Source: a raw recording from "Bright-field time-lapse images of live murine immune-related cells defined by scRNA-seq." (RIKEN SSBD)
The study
The depositors filmed single live mouse cells, isolated them with an automated cell picker and profiled each by single-cell RNA sequencing, which gave its type. One set covers three cell lines (T cell, leukemia, hematopoietic progenitor); the other covers primary blood CD4+ T, CD8+ T and B cells.

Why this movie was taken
It is one of many single-cell recordings made to pair live images with a sequencing-defined type; it was not chosen for an event. The cell is from a leukemia line, imaged in a mixture of the three lines (inferred from the file name). No treatment or stimulus is recorded; medium, temperature and substrate are unknown. Greyscale transmitted light, 20x objective, one focal plane, no fluorescent marker: brightness is optical contrast and depends on focus. 30 frames, 1 min apart, 0 to 29 min. The field is a 32 x 32 µm crop, enlarged 4x (0.08 µm per pixel as shown), with fixed contrast and no averaging. The crop appears re-centred on the cell in each frame (inferred), so travel cannot be measured and surroundings may shift. Any other cell in view is of unknown type.

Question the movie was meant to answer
What do this cell's shape, outline and internal texture look like over 29 min, and do they change?

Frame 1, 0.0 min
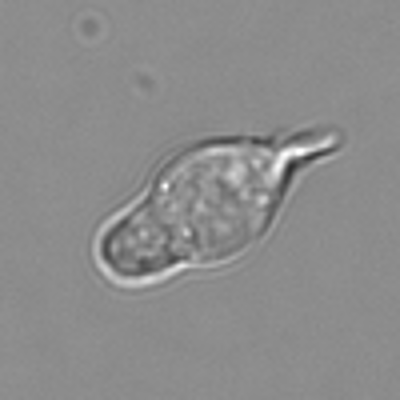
This leukemia cell is polarized rather than resting as a sphere: an actin cortex under its membrane, pulled on by myosin II, sets its outline. In other leukocytes, actin polymerization or pressure-driven blebbing pushes out a front while myosin contraction gathers the rear into a uropod, and unpolarized cells in suspension tend to round up. A share of cultured leukemia cells polarize this way without added stimulus (10-38% in chronic lymphocytic leukemia, PMC7010256). The recording asks how far this single cell's shape and internal texture hold or change over 29 min before sequencing identified its type; no stimulus is recorded.

At this moment the cell stretches about 23 µm from end to end. Its body, roughly 10 µm wide, probably holds the nucleus, although no nuclear border is clear. A blunt lobe about 6 µm wide bulges from one end beyond a shallow waist, and a thin, bent process about 5 µm long leaves the opposite end. Granules, probably vesicles, lipid droplets or other organelles, lie in both lobe and body, so the lobe is not a clear, freshly formed bleb. An organelle-bearing lobe fits a uropod, where lysosomes collect in migrating leukocytes (PMC8184920, PMC13503823). In another leukemia cell filmed for this set, a similar granule-bearing knob trails a long filament while thin processes and sheets form opposite. The lobe is therefore probably the rear and the process probably the front, perhaps a thin sheet seen edge-on, but one frame cannot show direction. The continuous outline suggests an intact cell, with no sign of fragmentation. The waist alone is not evidence of division.

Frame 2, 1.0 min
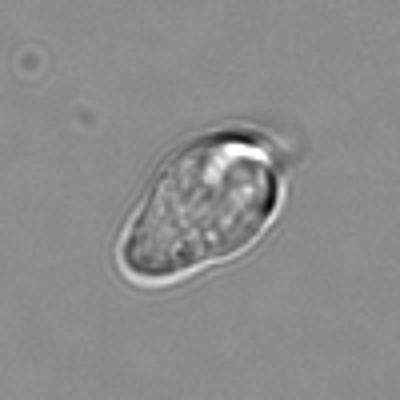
The cell has shortened and become more compact within a minute, from about 23 to 17 µm, probably as myosin II tightened its cortex and drew the lobe in. The lobe has widened and merged into the body, leaving only a slight dent on one flank, and granules now spread continuously across the former waist. Cytoplasm is therefore redistributing, which fits a reversible shape change rather than division.

The thin process is no longer a distinct projection. A blurred trace remains just beyond that end, so the process may have retracted, or it may have folded or tilted out of focus. The new high-contrast arc inside this end could be the folded process or a steeper surface bending light, so it does not establish a new organelle. Two nearby particles shifted together by about 5.5 µm relative to the cell, almost exactly along its long axis. If they are fixed to the substrate, the cell advanced process-first while the lobe followed, which makes the process the front and the lobe the uropod. Their matched shift also fits medium or stage drift, so this is supportive and not proof.

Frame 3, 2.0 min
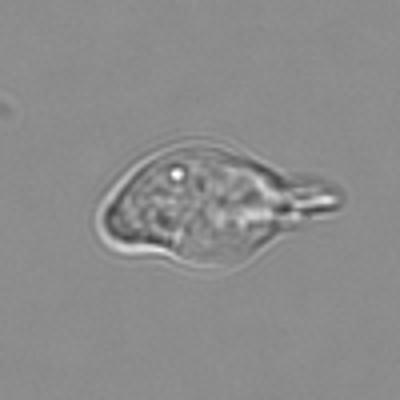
The cell has re-extended to about 20 µm and again carries a narrow process, roughly 5 µm long, opposite its blunt lobe. Either actin pushed the process out again within a minute or it persisted and swung back into focus. The high-contrast arc has gone, and streaks now run from the body into the process, which favours a folded or tilted projection over a new organelle. The long axis has also turned by roughly 30°, so the cell is pivoting or bending as well as lengthening.

The lobe keeps its dent on one flank, so some polarity survived the compact phase. One round, refractile granule about 1 µm across is newly conspicuous on the lobe side, probably a lipid droplet or vesicle moved into focus.

One particle remains in view. If it is one of the earlier pair and is fixed, the cell again shifted toward its process, which suits a front there and a uropod at the lobe; drift or mistaken identity could also explain this.

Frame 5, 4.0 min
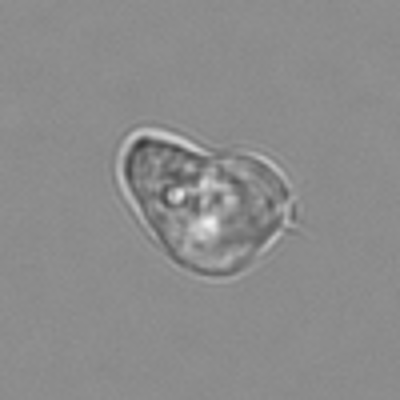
The cell is rounding toward a more compact form, probably as cortical myosin II draws both ends toward the body. At 3 min the process no longer projects and its end is nearly as broad as the rest of a 17 µm cell; there the outline fades and a bright and a dark patch flank the gap, so part of the process may point up or down out of focus, as at 1 min. By 4 min the cell is about 15 µm long, with only a roughly 2 µm remnant there, perhaps a stub or a folded edge. Retraction is likely by 4 min, though a part out of focus remains possible.

The lobe persists but now points to the other side of the cell's axis, and its dent has switched flanks. Either the cortex relaxed on one side and contracted on the other, or the cell rolled about its long axis. Polarity therefore survives while its direction changes. The refractile granule may be the same vesicle or droplet, now deeper inside but still on the lobe side. The outline is otherwise continuous, suggesting an intact cell.

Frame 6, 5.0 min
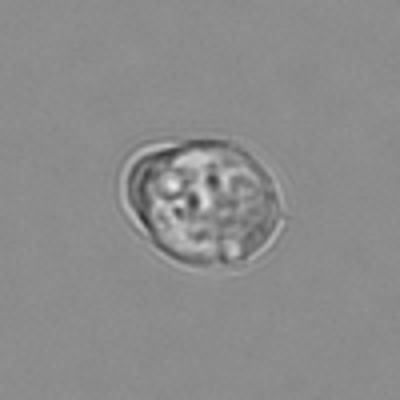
The cell has nearly completed its rounding, probably because myosin II tension in the cortex now outweighs whatever was holding the lobe out. It is an oval about 13 by 10 µm. The deep dent has filled to a shallow shoulder and the lobe is now a low cap on the body, while the opposite stub is reduced to a faint trace, supporting retraction of the process. Some polarity remains in the cap.

A crescent about 1–2 µm wide, with few granules, lies at the cap's edge, bounded inside by a dark arc. It could be organelle-poor cytoplasm in a new bleb or protrusion, or the folded edge of the collapsing lobe; one frame cannot decide.

The refractile granule, probably the same one, stays on the lobe side but looks broader. Several dark spots appear among the central organelles. A rounding cell usually thickens, so organelles changing focal plane explain this more simply than new vacuoles.

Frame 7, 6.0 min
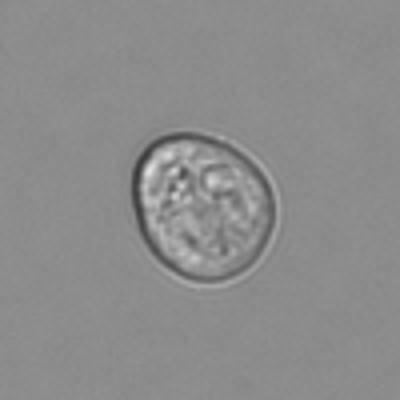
The cell has completed its collapse into a smooth, nearly egg-shaped body, probably because cortical tension is now balanced around the whole surface and no protrusion is being pushed out. It is about 13 by 10–11 µm, hardly more compact than a minute ago, so this step mostly smoothed the outline. The shoulder, the cap and the opposite stub have all gone, leaving a continuous convex edge. The long axis has turned by roughly 20–30°, and the slightly narrower end on the former cap's side is the only hint of polarity left.

The granule-poor crescent has disappeared within this minute. A retracted or refilled bleb, or a fold pulled flat, would both fit.

The organelles now look different: fine granules cluster near the narrower end, and a rounded, bordered compartment about 2 µm across lies nearer the middle. It could be the earlier refractile vesicle or droplet, displaced. Because the rim also became evenly dark, a focus change or cell roll may explain much of this rearrangement.

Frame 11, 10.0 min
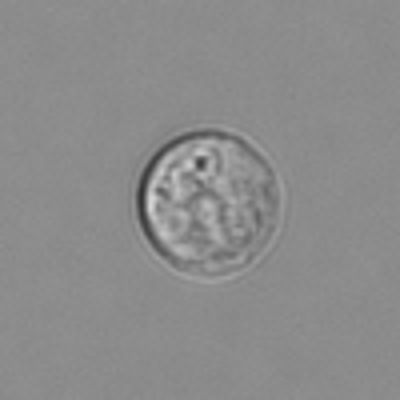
The cell has lost its last polarity and holds a nearly round form, probably because cortical tension is now similar all around and little adhesion opposes it. My 6 min note called the collapse complete one step early: the egg-shaped end broadened by 7 min, and the cell then stayed about 11–12 µm across without a lobe or tail. A solid of revolution drawn from the outline has the same volume now as when the cell was elongated, so this is probably true rounding and not an elongated cell seen end-on.

Inside, the organelle pattern changes almost completely every minute. A refractile body just over 1 µm across, probably a lipid droplet or vesicle, sits at the rim at 7 min and lies nearly 3 µm away at 8 min. The dark spots at 9 and 10 min may be the same body seen at another depth, since focus can reverse its contrast, but they lie about 5 µm apart, so the link between them is weak. Rolling of a loosely attached cell would explain such changes, though transport, stirring or focus shifts could also contribute.

At 10 min a thin, granule-poor margin bounded by a dark inner arc lines one side. It may be a shallow bleb or a tilted edge. Rounding alone does not show mitosis; no chromosome plate is recognizable.

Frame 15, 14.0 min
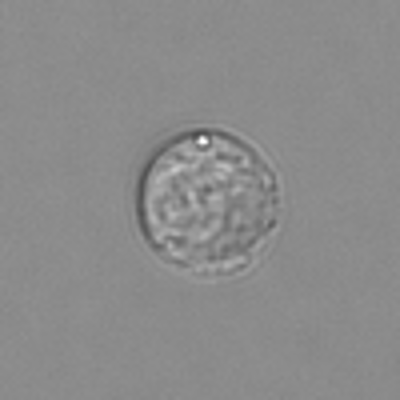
The cell stays round while its contents and surface keep shifting, so cortical tension still holds the overall form without a new lobe or tail. It remains about 11–12 µm across, and no division furrow or chromosome plate appears.

From 12 to 14 min one refractile body about 1 µm across, probably a lipid droplet or vesicle, creeps only about 1.5 µm along the cortex while the other granules rearrange each minute. That weakens simple rolling as the whole explanation, unless the body lies near the rolling axis. Organelle transport, cytoplasmic stirring or focus shifts could contribute, and the link to the earlier dark spot is uncertain.

The granule-poor margin seen at 10 min is gone at 11 min. That side is then scalloped at 12 min, smoother with a clear margin at 13 min, and uneven again at 14 min. Small blebs or ruffles that come and go would fit, showing a round but active cortex. However, the fading rim there also suggests tilt or defocus, so blebbing is not established.

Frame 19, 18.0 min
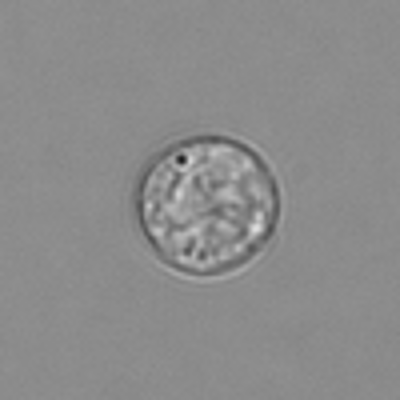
The cell holds its sphere while its surface grows smoother, so cortical tension still exceeds any protrusive push. It stays about 11–12 µm across with no lobe, tail or furrow. The uneven flank seen at 14 min gives way to a continuous convex edge by 16 min and an evenly defined outline at 18 min. Blebs or ruffles may have subsided, but the even rim could equally mean that the cell's edge came level with the focal plane.

The refractile body drifts about 2 µm along and slightly inward from the cortex over four minutes. It is bright through 16 min, only a faint spot lies on its path at 17 min, and a dark one follows at 18 min. This is most simply one droplet or vesicle crossing focus, which shows that such a body can turn from bright to dark, as I proposed at 9 and 10 min, without proving that those spots were this one. Its slow, steady path close to the cortex argues against fast rolling; slow rolling, transport or a focus shift could explain it.

At 15 min an angular border crosses the interior, perhaps a nuclear edge or fold, but it is gone a minute later, so its identity stays open.

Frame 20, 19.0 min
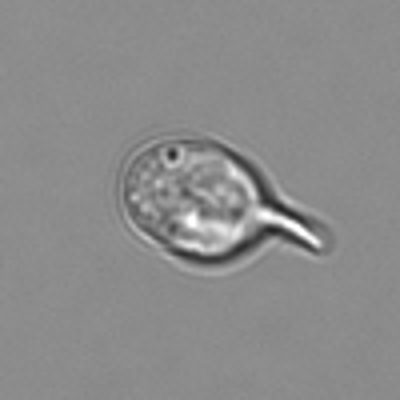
The cell has broken its round symmetry and become polarized again within a minute, probably because actin pushes out a front at one end while myosin II keeps the rest of the cortex tense. A process about 5–6 µm long and 1–2 µm wide now leaves one end, drawing the flanks into a cone at its base. The body has narrowed to about 9 µm, and overall length has risen from 11 to about 17 µm. My 10 min loss of polarity was therefore a reversible change in shape, not a permanent one.

The process resembles the earlier one, which led when the cell shifted past nearby particles, so an active protrusion or the edge of a thin sheet fits better than a uropod or retraction fibre; without measurable travel now, direction stays open. The estimated volume is unchanged while the body narrows, as expected if the sphere itself deformed. A process hidden above or below the sphere could have swung into view, but the dark droplet or vesicle, probably the same one, barely moved, arguing against a large tip of the whole cell.

Fine granules lie opposite the process, where the thin rim could mean a flatter end or tilt.

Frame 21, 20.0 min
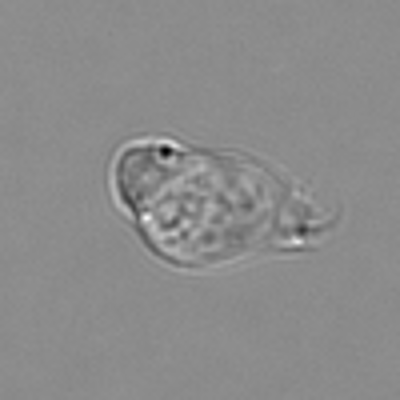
The cell is now deforming at both ends, probably because it is setting up a front and a rear: actin spreads one end into a thin sheet while contraction gathers the other into a uropod. A blunt lobe about 5–6 µm wide has bulged out opposite the process within a minute, set off by a sharp dent on one flank and a shallow one on the other. The dark droplet, probably the same one, sits on the lobe's rim, so the lobe formed on the side where that droplet already lay. The lobe looks finer-grained than the densely granular body, so a pressure-driven bleb filled with cytoplasm is also possible. Lobe, body and opposite process recreate the 0 min arrangement at about 18–19 µm long, so the cell can rebuild this polarity.

The slender process has become a faint, fan-like region about 4 µm wide with a curved filament at its tip. Spreading into a thin lamella fits, and sheets like this form opposite the organelle-bearing knob in other leukemia cells of this set, though folding or defocus could also broaden it. The fan as the front and the lobe as the rear is the likelier reading, but no travel can be measured here.

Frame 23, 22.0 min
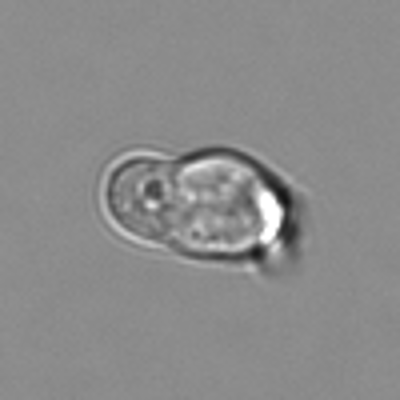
The cell is probably folding or drawing in its front while cytoplasm fills the opposite lobe, so its two ends change together. By 21 min the fan is only a blur beyond the body, and the cell has shortened from about 18–19 to 15–16 µm. The lobe first blends into one flank, then by 22 min widens to about 7 µm behind a shallow waist on both sides. Fine granules now occupy it, which suits an organelle-bearing uropod better than a clear bleb. The dark droplet, probably the same one, sits about 3 µm inward from its earlier site and looks broader, fitting flow or rolling plus defocus.

An intense crescent marks the process end, recalling the arc at 1 min. A thin front lifted off the substrate and folded back, making a steep surface that bends light, explains it better than a new organelle. Rim contrast now differs between lobe and body, suggesting they lie at different heights, so the process may be tilted rather than fully absorbed. The broad waist alone does not indicate division.

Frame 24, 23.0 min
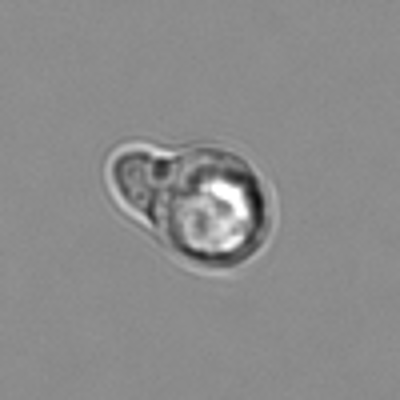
The cell is drawing itself into a rounder outline while its lobe narrows, probably because its body and front are tipping up off the substrate as the cortex contracts. Within a minute the lobe narrows from about 7 to 5 µm, with a sharper notch on one flank and a nearly straight opposite flank. Overall length drops to about 14 µm, and the volume estimated from the outline falls by roughly a fifth although a cell should not lose that much in a minute. Part of the body is therefore probably turned toward or away from the viewer, and the lobe narrowing could partly be a change of view. The lobe expansion seen at 22 min did not continue.

The blurred trace beyond the process end has gone, and the intense arc now curves inside the body, with a paler margin about 1–2 µm wide outside it. The lobe keeps a thin rim while the body's is thick, so they lie at different heights. A process folded over or under the body, or a steep step between thick centre and thin edge, would fit; complete retraction is not shown. The dark droplet, probably the same one, has moved nearly 2 µm to the notch, consistent with rolling or flow. The asymmetric notch alone is not evidence of division.

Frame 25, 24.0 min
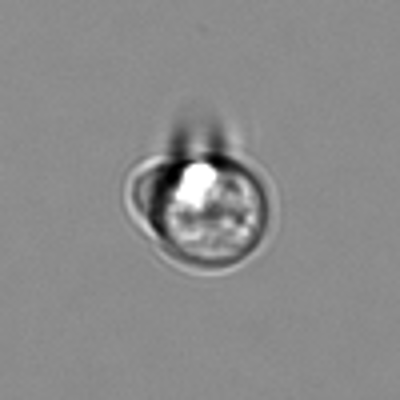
The cell keeps its lobe on the same side while its process stands out from a different part of the surface, so its front has probably bent round or been remade and the cell has not simply turned. Between 22 and 24 min the lobe's direction changes by only about 5°, yet the process goes from opposite the lobe to roughly a quarter-turn from it; rolling of a rigid cell would have carried both. Overall length falls from about 14 to 12 µm, probably with continued cortical contraction, and the lobe is now a shallow cap that looks nearly granule-free, set off by a dark, steep border. Organelles may have withdrawn into the body, although tilting of the lobe beneath or above it could also hide them.

Two blurred streaks, about 3 µm apart, run 4 µm or so beyond the rim. They are probably the edges of one process rising out of focus, and the intense patch at its base probably marks a steep surface concentrating light, not a new organelle. Either the process seen earlier folded and swept round, or one front was withdrawn and another pushed out; fronts in another leukemia cell of this set shift round the body within a minute while its knob stays put. The dark droplet can no longer be identified.

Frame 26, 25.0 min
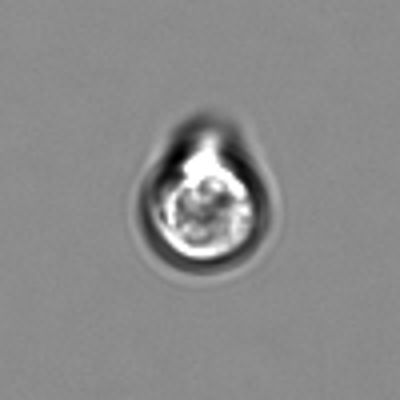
The cell has gathered into a pear shape, probably because cortical contraction drew the last of the lobe into the body while cytoplasm or cortex broadened the base of the process. The granule-free cap is gone, leaving only a faint double edge on that flank, so it was absorbed or has turned beneath the body. The two streaks are replaced by one closed, blunt cone about 3–4 µm long, supporting my reading of them as the edges of a single process. The cell is now about 13 µm long and 10 µm wide, with one pole instead of two competing projections.

The cone may be the old process shortening and thickening, or the same process seen at a new tilt; its blurred tip shows that it still leaves the focal plane. A thick dark rim and bright inner band now surround the granular centre. This fits a taller, rounder cell acting as a lens, or a focus shift, so the band does not establish a nuclear border.

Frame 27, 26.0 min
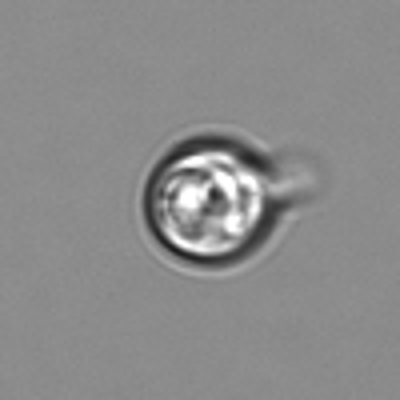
The cell has become a nearly round body about 10–11 µm across with a separate process, probably because cortical tension drew the broad base of the cone back into a sphere while a slender protrusion persisted or was pushed out anew. The process now stands about 4–5 µm beyond the rim, roughly 75° round from the cone's position a minute ago. The whole cell may have rolled or pivoted, carrying one process with it, but at 22–24 min the process moved round the body while the lobe stayed, and this cell can raise a process within a minute. A front that bends round or is withdrawn and remade is therefore just as likely.

The process is pale and blurred, so much of it probably lies above or below the focal plane. Its view here suggests that the short cone at 25 min may have been partly a tilted projection and not simply a process being absorbed.

The granular centre has been replaced by two refractile patches, a dark spot and curved borders, as rolling or a change of height would produce. These could be droplets, vesicles or folds; none can be matched to the earlier droplet.

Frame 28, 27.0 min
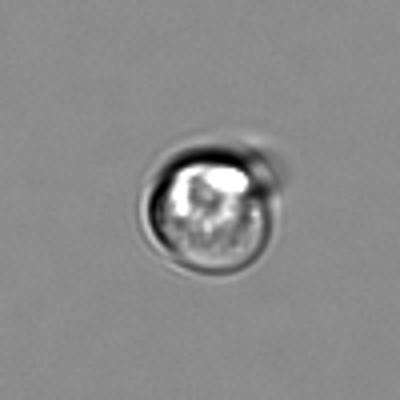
The cell keeps its compact body, about 10 µm across, but has drawn in or folded its process and may be starting to polarize again. Within a minute the process shrinks from 4–5 µm to a stub about 1–2 µm long lying against the rim, roughly 20–25° round from its earlier site. Myosin-driven retraction could do this, but because this process has repeatedly gone from view and returned, folding or tilting over the body is at least as likely.

The cortex now differs between two halves. The half nearer the stub has a thick, dark rim and an intense patch about 3 by 2 µm, probably a steep surface focusing light and not a new organelle. The opposite half has a thin rim and fine granules, and a small step in the outline marks the border on one flank. This resembles the lobe–body contrast at 22 min, so cytoplasm may be pushing into a broad, lower lobe, though tilt could also explain it. No division furrow is evident.

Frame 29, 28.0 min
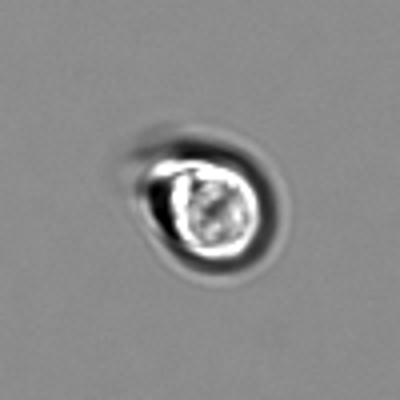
The cell has returned to a pear shape, probably because cortical tension keeps the body compact while one protrusion draws out a pole. It is now about 13 µm long and 10 µm wide, with a cone at one end whose blurred streaks fade a couple of micrometres beyond it. The stub has gone from its 27 min site and the cone lies roughly 110° round from it. The cell may have rolled or pivoted, carrying its process with it, or it may have withdrawn one front and pushed out another within the minute; with no lobe or droplet left as a landmark, the frames cannot separate these.

The step between thin-rimmed and thick-rimmed halves has vanished, so the broad lobe I suggested at 27 min did not develop; tilt explains that contrast better. A thick rim and intense inner band again encircle a granular centre, as at 25 min, fitting a taller or raised cell bending light or a focus shift. The intense streak and dark wedge in the cone probably mark steep or folded surfaces, and the centre cannot be identified as the nucleus.

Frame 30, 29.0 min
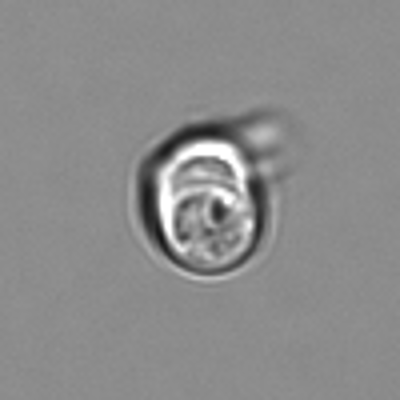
The cell ends the recording still remodelling, with cortical tension probably drawing its cone into an oval body, about 12 by 10–11 µm, while a slender process remains or has been remade. That process now reaches about 4 µm beyond the rim, roughly 110° round from the cone a minute ago. Its paired pale patches and blurred streaks resemble the 24 and 26 min views, so it is again a thin protrusion out of focus; rolling or pivoting with one process, or retraction and regrowth of a searching front, would both fit.

Inside, a curved double border now separates a smoother cap from a rounded granular region about 6 µm across. A lobe folded over the body would fit, as would a nuclear edge. The thicker rim around the cap suggests a height difference, favouring the fold. A dark spot over 1 µm wide could be a droplet or vesicle, but cannot be matched to the earlier one.

Over 29 min, this cell alternated between polarized and rounded forms without visible division or fragmentation, so no single frame represents its shape or texture.

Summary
This leukemia cell behaves as a tense, fluid-filled body. An actomyosin cortex probably rounds it, while local contraction, actin-driven protrusion or blebbing breaks that symmetry; no marker shows these forces directly. At 0 min the cell was polarized, about 23 µm long, with a blunt granular lobe opposite a slender process. The lobe is probably a uropod and the process a thin front: the cell shifted process-first past two particles by about 5.5 µm in the first minute, and in another leukemia cell of the set a similar knob trails a filament while sheets form opposite. It shortened at 1 min, re-extended at 2 min, then lost the process and absorbed the lobe by 6 min. From 7 to 18 min it stayed nearly round, about 11–12 µm across, at an estimated volume matching the elongated cell, so the rounding was probably real. Organelles rearranged each minute, through rolling, transport or focus change.

At 19 min a process 5–6 µm long stood out within a minute, and at 20 min a lobe bulged opposite while the process became a faint fan, recreating the starting arrangement. The cell then compacted again from 21 to 24 min, its body probably tipping up, while the process moved round from opposite the lobe and the lobe stayed in place. From 24 to 29 min it alternated between pear-shaped and rounder views, with an out-of-focus process at changing positions, through bending, remaking of the front, or rolling. It showed no division or fragmentation.

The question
The movie answers this partly. Outline and shape change clearly: the cell is lobed and tailed at 0 min, smooth and egg-shaped at 6 min, round from 7 to 18 min, tailed at 19 min, two-ended at 20 min, pear-shaped at 25 min, and oval with a blurred process at 29 min. The outline gives no sign of rupture. Texture also changes, from fine granules with a thin rim early on to a thick dark rim and intense inner band at 25 and 28 min and around the cap at 29 min. One focal plane cannot separate real organelle movement from rolling, tilt or defocus, and no nucleus can be identified securely. Travel is unmeasurable apart from the brief particle shift, and one cell cannot show what is typical of the line; two other leukemia cells viewed for comparison kept a knobbed, polarized shape in most frames.

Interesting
1. The cell rebuilt a lobe opposite a process at 19–20 min after about 12 min of roundness, and the lobe formed where a droplet already sat near the cortex. A lasting axis could guide this: in T cells the centrosome lies in the uropod, and uropod receptors stay clustered even when microtubules are disrupted (PMC2808253). Polarity could also arise anew. I am confident of the recurrence, but not of memory. Imaging labelled centrosome, actin and myosin II in 3D, with and without myosin inhibition, would test it.

2. A process appeared at different angles from 22 to 29 min. The lobe held its direction from 22 to 24 min while the process moved by more than 90°, so rigid rolling cannot explain that step; a front that sweeps or is remade can. After 24 min no landmark remains and rolling is still possible. Fast z-stacks with membrane and actin markers would test it.

3. A refractile body about 1 µm across drifted slowly near the cortex from 12 to 18 min and turned from bright to dark. It is probably one droplet or vesicle crossing focus; its identity is uncertain. Lipid and lysosome dyes, plus microtubule depolymerization, could identify it and test for transport.

